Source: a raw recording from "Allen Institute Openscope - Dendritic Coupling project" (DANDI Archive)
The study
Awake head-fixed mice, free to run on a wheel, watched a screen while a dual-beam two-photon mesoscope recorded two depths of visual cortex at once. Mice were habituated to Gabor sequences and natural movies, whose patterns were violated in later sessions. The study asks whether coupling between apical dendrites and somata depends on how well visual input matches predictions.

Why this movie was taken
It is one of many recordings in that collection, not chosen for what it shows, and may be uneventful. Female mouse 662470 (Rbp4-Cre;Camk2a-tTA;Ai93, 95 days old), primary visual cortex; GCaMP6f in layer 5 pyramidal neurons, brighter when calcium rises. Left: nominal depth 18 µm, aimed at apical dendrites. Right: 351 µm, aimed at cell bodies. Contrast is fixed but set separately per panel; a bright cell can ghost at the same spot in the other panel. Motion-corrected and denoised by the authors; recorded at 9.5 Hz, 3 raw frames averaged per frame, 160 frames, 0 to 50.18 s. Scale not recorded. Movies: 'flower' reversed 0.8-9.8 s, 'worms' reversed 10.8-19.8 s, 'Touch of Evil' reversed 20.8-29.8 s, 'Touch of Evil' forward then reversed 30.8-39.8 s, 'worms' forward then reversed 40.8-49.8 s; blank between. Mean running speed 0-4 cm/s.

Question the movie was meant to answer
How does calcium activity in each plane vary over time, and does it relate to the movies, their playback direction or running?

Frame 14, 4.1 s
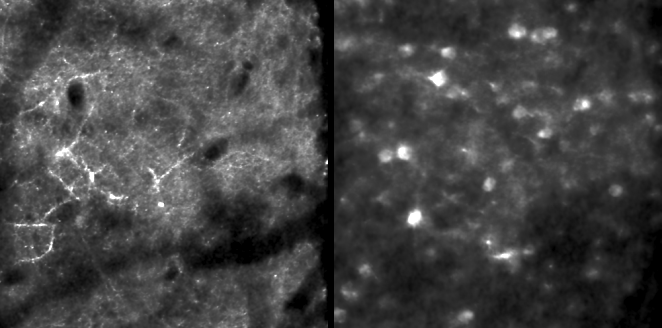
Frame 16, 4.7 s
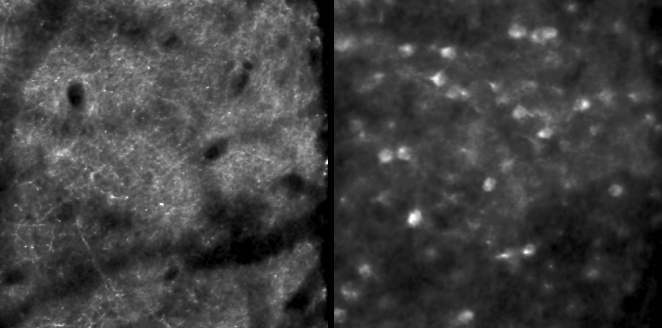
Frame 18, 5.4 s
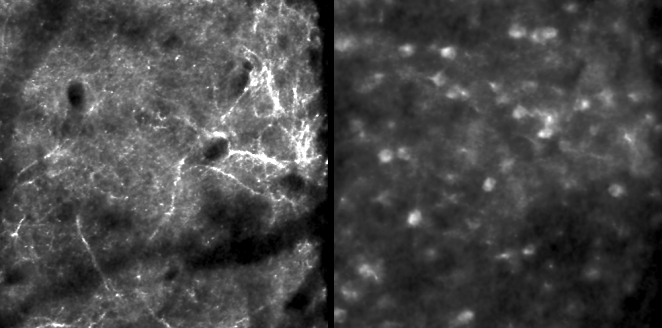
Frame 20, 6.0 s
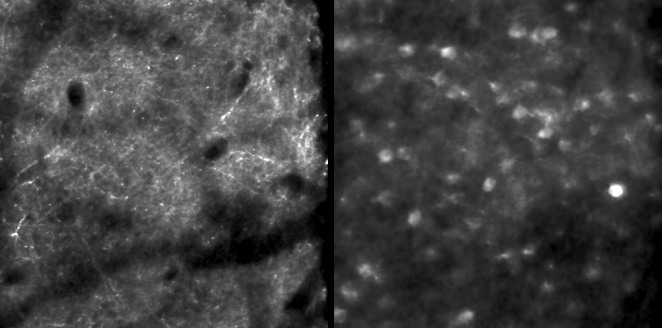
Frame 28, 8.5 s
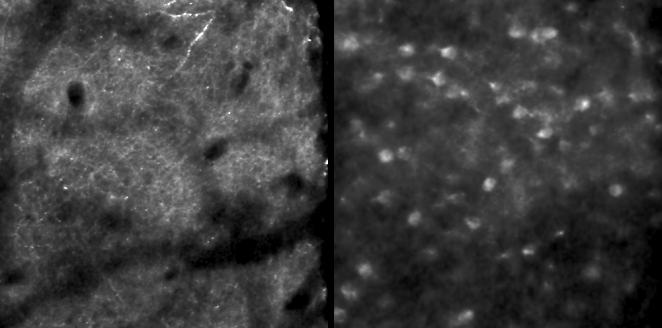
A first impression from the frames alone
The same tuft pieces and the same two somatic profiles appear to activate together twice, 13 s apart. Seen: at 4.1 s and again at 16.1-17.0 s, a forked branch near the central vessel, a chain of short thick segments and a bright spot below the fork light at what look like the same places. The elongated deep profile and the star-shaped soma are bright both times. The long branch reaching the fork is bright only in the second bout. The elongated profile also brightens, more weakly, at 47.0 s with no extensive tuft event, and the star-shaped soma brightens near 9.5 and 27.1 s without one. Inference: either one neuron whose branches fill to different extents, or a small group of cells that fires together. The notes treated the two bouts as separate. If the elongated profile is the parent, this would be a within-cell case of variable soma-tuft coupling. Alternatives: crossing branches of different cells, and chance overlap, since both bouts fall in slow running.

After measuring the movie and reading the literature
One neuron's dendrites usually fire with one cell
The same dendrite pieces near the brain surface lit together three times, each time with the same deep cell, but in a fourth event that cell lit with no detectable signal in those dendrites, as would be expected if weak firing sometimes fails to spread outwards.

What could not be tested comes first: there is no z-stack, and only 480 of 37,408 raw frames were available, so which soma owns the dendrites is inferred from coincidence.

The first reader saw the same pieces of apical tuft light twice, 13 s apart, and asked whether one neuron fills to different extents or several cells fire together. The repeat is real. Fork, chain, bright spot and an unlisted branch node register to within 0.3 px and their traces correlate at 0.88-0.97.

A third, fainter event was missed. At 0.6 s only these core pieces light, with the elongated deep profile and without the star-shaped soma. In all, the core lit in 3 events, each with the elongated profile (3 of 3). The sparse event matters because the big bouts are population events, when many cells coincide.

The same field 11 days earlier helps. There the long branch fires once alongside a soma at (288,229), with chain, spot and node flat; the fork rises slightly, perhaps spill from the junction. So the long branch is probably a different neuron. The elongated profile also fires once, with clear fork and arc signals but little in chain, node or spot: a partial repeat. At 98 days both are silent. The star and the soma at (184,30) fit less well, having events without the core.

Three results weaken the pairing. With the big bouts removed, the elongated profile ranks only 17th of 101 deep peaks against the core; it ranks first only if the 47 s event is removed too, which is circular. Single pieces also light alone at other times, mostly explained by crossing branches. Peaks of the elongated profile are clipped by the display.

At 47.3 s the elongated profile rises by 0.196, against 0.161 at 0.6 s, with the same footprint (r 0.97), yet no shared piece responds (|z| <1.2). So of its 5 events in two movies, 3 carry the core, 1 a partial tuft signal and 1 none. Focus is steady. Three-frame averaging (0.3 s) could make sequential events look simultaneous, and denoising could hide a weak tuft signal, though the similar 0.6 s event survived it. Attenuation of weak firing is inference, and nothing here extends beyond this one cell. The 0.6 s, 47.3 s and 84-day events fall in bins without running.

The behaviour is established: in awake V1 about 40% of layer 5 somatic events, mainly small ones, fail to reach the distal tuft, while sibling branches are highly correlated (PMC6974354). The record describes no such event and no source paper was found. What is left is a candidate soma-tuft pair to follow through the full sessions.

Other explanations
1. One neuron including the long branch, filled branch by branch: against, at 84 d the long branch fires with another soma while chain, spot and node stay flat, and ratio drops from about 1 to 0 at the junction. 8%.
2. Small co-firing group with the core pieces from several cells: for, both big bouts are population events (24 and 17 of 104 deep peaks active at f13 and f53) and single pieces light alone at other times; against, the sparse f3 event. 12%. That the star and (184,30) join the big bouts fits group activity.
3. Chance overlap or crossing dendrites: rejected for the core by sub-pixel registration and 3 joint events; true for the long branch and bout-1 left branches, and a likely cause of the single-piece events. <3% for the core.
4. Crosstalk ghosts: present elsewhere (e.g. (184,30) in the tuft plane), but no deep profile has the fork or chain shape. <3%.
5. Running: f3, f151 and 84-d f64 fall in bins of 0 cm/s, so running is not required.
6. Parent outside the deep field or depth, elongated cell only a partner: 30%.
7. f151 is another process superimposed on the elongated profile: footprint r 0.94-0.97 argues against, not excluded.
8. Processing: the authors' denoising could suppress a weak tuft signal at f151. At f3, with a slightly smaller somatic step, the tuft signal survived the same processing, so this is unlikely but not excluded.

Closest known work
PMC6974354 (opened by passages; eLife 2019, awake mouse V1 L5, GCaMP6s) is nearest. Same: sibling tuft branches r 0.92; soma and tuft highly coupled; about 40% of somatic events, mainly small ones, do not reach the distal tuft; branch-specific events rare. Differs: identified neurons there; here pairing inferred from coincidence, with GCaMP6f, which that paper says underestimates soma-to-dendrite attenuation. Left as new: only this example, and a same-field match across days.
PMC10192216 (opened by passages): earlier OpenScope dataset; same fields over days, dendritic segments likely including independently active segments of the same neurons; in the passages read, no soma-tuft pairing.
PMC13050696 (abstract opening only): review of variable back-propagation in distal apical branches and tuft.
PMC10860604 (abstract opening only): pattern-violation responses in somata and dendrites.

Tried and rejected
Star soma as parent: silent at f3, fires at f31 and f87 with no matching tuft event; at 98 d it rises with a different curved branch. Soma (184,30) as parent: best whole-movie r (0.92 with chain) but two 84-d events with no core activity. Count of deep peaks active in all three main-movie bouts: 3 of 104 at threshold 0.05, about what independence gives (about 1.6), so the count alone is weak. Correlation with the bouts removed: elongated profile 17th of 101, which went against the pairing; removing f151 as well makes it 1st but is circular. The 44.2 s flash is a neighbour. Single-piece events: spot f22 and fork f74 in the main movie; at 84 d arc f135 (z 40) and chain f34, f159; 98-d chain f127 goes with the star's curved branch. The maps of f74, f34 and f135 show other branches lit, so crossing processes are likely; f159 is an isolated chain spot and stays unexplained.

